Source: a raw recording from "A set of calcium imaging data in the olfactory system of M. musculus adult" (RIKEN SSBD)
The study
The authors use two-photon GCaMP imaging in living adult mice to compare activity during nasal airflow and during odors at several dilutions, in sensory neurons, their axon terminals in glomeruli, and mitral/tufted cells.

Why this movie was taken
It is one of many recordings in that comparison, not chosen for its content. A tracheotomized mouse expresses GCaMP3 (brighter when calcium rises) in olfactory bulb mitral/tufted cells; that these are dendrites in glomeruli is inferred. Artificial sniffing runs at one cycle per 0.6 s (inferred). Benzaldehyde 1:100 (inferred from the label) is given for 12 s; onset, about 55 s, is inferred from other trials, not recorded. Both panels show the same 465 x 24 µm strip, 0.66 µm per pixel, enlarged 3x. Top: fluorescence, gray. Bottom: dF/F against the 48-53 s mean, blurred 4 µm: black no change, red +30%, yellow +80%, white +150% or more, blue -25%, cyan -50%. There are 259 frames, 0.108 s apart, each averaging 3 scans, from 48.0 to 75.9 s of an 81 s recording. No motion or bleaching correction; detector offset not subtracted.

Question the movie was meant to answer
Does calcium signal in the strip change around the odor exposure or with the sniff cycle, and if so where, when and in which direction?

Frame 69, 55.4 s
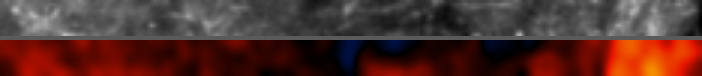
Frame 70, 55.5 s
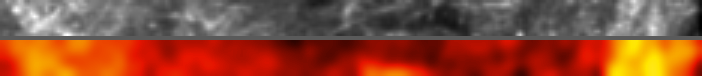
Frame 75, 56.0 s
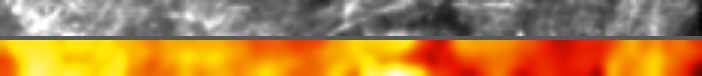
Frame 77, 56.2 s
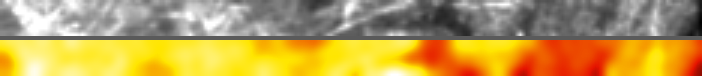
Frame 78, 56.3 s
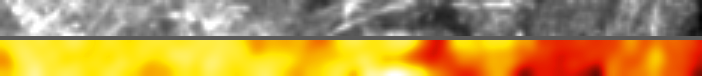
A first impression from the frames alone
The tufts that switch on first with odor are also the last to fall silent, and they do not build up from sniff to sniff. Seen: these tufts surge a frame ahead of the others (55.4 s) and reach about +80% on both the first and second odor sniffs. The opposite end instead roughly doubles, from about +50 to +100%. The leading end then loses its floor early, near baseline between sniffs by 67.1 s. Yet at 67.9 and 68.7 s it stands near +15 to 20% while most of the strip is at or below baseline. That is as high as its late odor pulses. Inference: a high-affinity glomerulus would cross threshold early as concentration rises, saturate on the first sniff, and still be driven by odor traces after the valve closes. Alternatives are an off-response, release from lateral inhibition imposed by the strongly driven glomeruli, or airflow drive returning at once. Against a single sensitive glomerulus: the late pulses cover everything beyond 350 µm, whereas the early surge starts only beyond about 400 µm.

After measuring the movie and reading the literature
Early-in-the-sniff glomeruli lead the odor response
In four repeat trials, one end of the imaged strip lights up about 80 thousandths of a second before the opposite end when odor arrives, and the same end already peaks earlier in odor-free sniffs, so its lead need not mean special sensitivity; whether its pulses after the odor are airflow or leftover odor is not settled.

The deciding tests could not be run: no dilution series, blank trial, airflow-off trial or odor trace was offered. What follows compares four repeat trials of one strip in one animal.

The first reader saw one end of the strip respond first to benzaldehyde, fail to grow from sniff to sniff, and still pulse after the rest went quiet, and suggested a sensitive glomerulus that detects the odor early and its last traces late.

The lead is real in 4 of 4 trials. The stretch beyond 400 µm reaches half its first peak about 80-90 ms before the opposite end, and the 350-400 µm stretch also leads by 30-70 ms. Lack of build-up holds only beyond 400 µm: second over first peak is 1.03-1.21 there, 1.3-1.6 in regions A, B and C, and 1.7-2.3 in the 350-400 µm stretch. So the reader's stretch is at least two units. Faster decay between sniffs contributes to the flat response.

Both units also peak early in odor-free sniffs: the 400 µm stretch precedes the opposite end by 152-196 ms in 4 of 4, and the troughs are shifted too. An early sniff phase would let them lead the first odor sniff without a lower threshold. It is not sufficient: the opposite end precedes its neighbor at odor onset in 4 of 4, although it peaks later in odor-free sniffs. Odor drive must matter as well.

After odor, regions A and C lose much of their airflow rhythm in 4 of 4, while the early end and the 120-210 µm stretch keep more of theirs, so part of the contrast is the others going quiet. The early end's pulses exceed its pre-odor pulses in only 2 of 4 trials, the same two in which its baseline was rising before odor. The timing of the first three pulses has returned to the airflow phase in 1 of 4 and lies between odor and airflow in 3 of 4; later pulses have returned in 3 of 4. Airflow, leftover odor and rebound therefore remain open for the first second or two. A published study attributes similar transients to incomplete clearance.

The movie is a three-scan average at 0.108 s, so leads of 30-90 ms are interpolated; averaging acts equally on all regions and cannot by itself create a repeated regional order, though line-scan and motion effects are smaller than the leads only by inference and a two-trial motion check. The excerpt limits baseline to 7 s. Detector offset and missing bleaching correction affect percentages more than timing.

Observation partly confirmed; mechanism undecided. Side-by-side adapting and building glomeruli are known (PMC8059884). Glomerulus-specific airflow phase is known from citations of the probable source paper, which I could not read.

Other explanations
(1) High-affinity glomerulus, saturated on the first sniff, then driven by lingering odor. For: large first response, flat sniff 1 to 2 in F (4 of 4); onset order of A before B is not given by airflow phase, so odor drive matters; raised post-odor pulses (2 of 4) and intermediate phase (3 of 4); small transients just after odor were attributed to incomplete clearance in PMC6597857. Against: E shares early onset and late pulses but builds up 1.7-2.3 fold, so one glomerulus cannot explain the stretch; F pulses not raised in 2 of 4; an early pre-odor phase exists without odor; fast decay in F. Not excluded. Probability for one sensitive glomerulus as the whole account 0.15; sensitivity of F contributing to its lead 0.35; odor trace contributing to the first one to three pulses 0.45.
(2) Off-response, rebound or release from lateral inhibition. For: raised level in main and FOV2_4. Against: A and C fall as low in FOV2_2 and FOV2_3 without a raised F. Probability 0.15.
(3) Drift: F baseline rises 0.7 to 1.0%/s before odor in FOV2_4 and main, about ±0.1 in the other two, the same two trials with a raised level. Continued drift would overshoot, but part of the level may come from it, 0.3. Drift does not explain the larger sniff-locked amplitude.
(4) Motion, focus, display: under 0.03 for the lead.
(5) Indicator saturation in F on the first sniff: not testable, 0.15.
(6) Cell type: the early stretches may contain more early-phase tufted cells and the others more mitral dendrites. Tufted and mitral phases differ without odor in PMC7378796. Not testable; compatible with the phase reading.

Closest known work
Nearest opened: PMC8059884 (passages): glutamate input to mitral/tufted cells adapts, facilitates or is suppressed over successive inhalations, differing between glomeruli for one odor and with concentration. Same: adapting and building glomeruli side by side. Differs: glutamate sensor; no airflow-phase comparison with odor onset in the passages read.
PMC6597857 (passages): diverse inhalation latencies; clean-air responses in 9.5% of superficial tufted cells; post-odor transients attributed to incomplete clearance. Differs: 0.25 Hz sniffs; too few clean-air responses to compare latencies.
PMC7378796 (passages): sniff-locking without odor, tufted and mitral phases differ. Differs: no odor onset order seen.
PMC12506969 (passages): airflow sensing in the bulb; background.
Iwata et al. 2017, Neuron: not opened, known only through citations; probably the closest of all.
PMC4585128, PMC12236928: openings only; habituation, and earliest-activated glomeruli across concentrations.
Left as new: only the within-strip pairing of pre-odor sniff phase with odor onset lead in E and F, and its failure for A against B. This was not seen in passages read, but the source paper may contain it.

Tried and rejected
350-460 µm as one unit: rejected, E builds up and F does not. 'Last to fall silent' as unique: rejected, B and Bc keep pulsing. Onset order explained wholly by airflow phase: rejected; column rank correlations 0.15, 0.36, 0.33, 0.48, bins not independent, and A against B is in the wrong order 4 of 4. Immediate return to airflow phase: my own first reading, cut down; supported in 1 of 4 with a same-window reference. Retained pulsing as a general function of late drive: rejected, fails in FOV2_3. Earlier phase as mere faster decay: not supported, troughs shift too. Motion: rejected. The automatic picker missed D's first peak in FOV2_3, value not used. Post-odor phase of C not used (amplitude near zero); A is also weak there, hence B as reference.

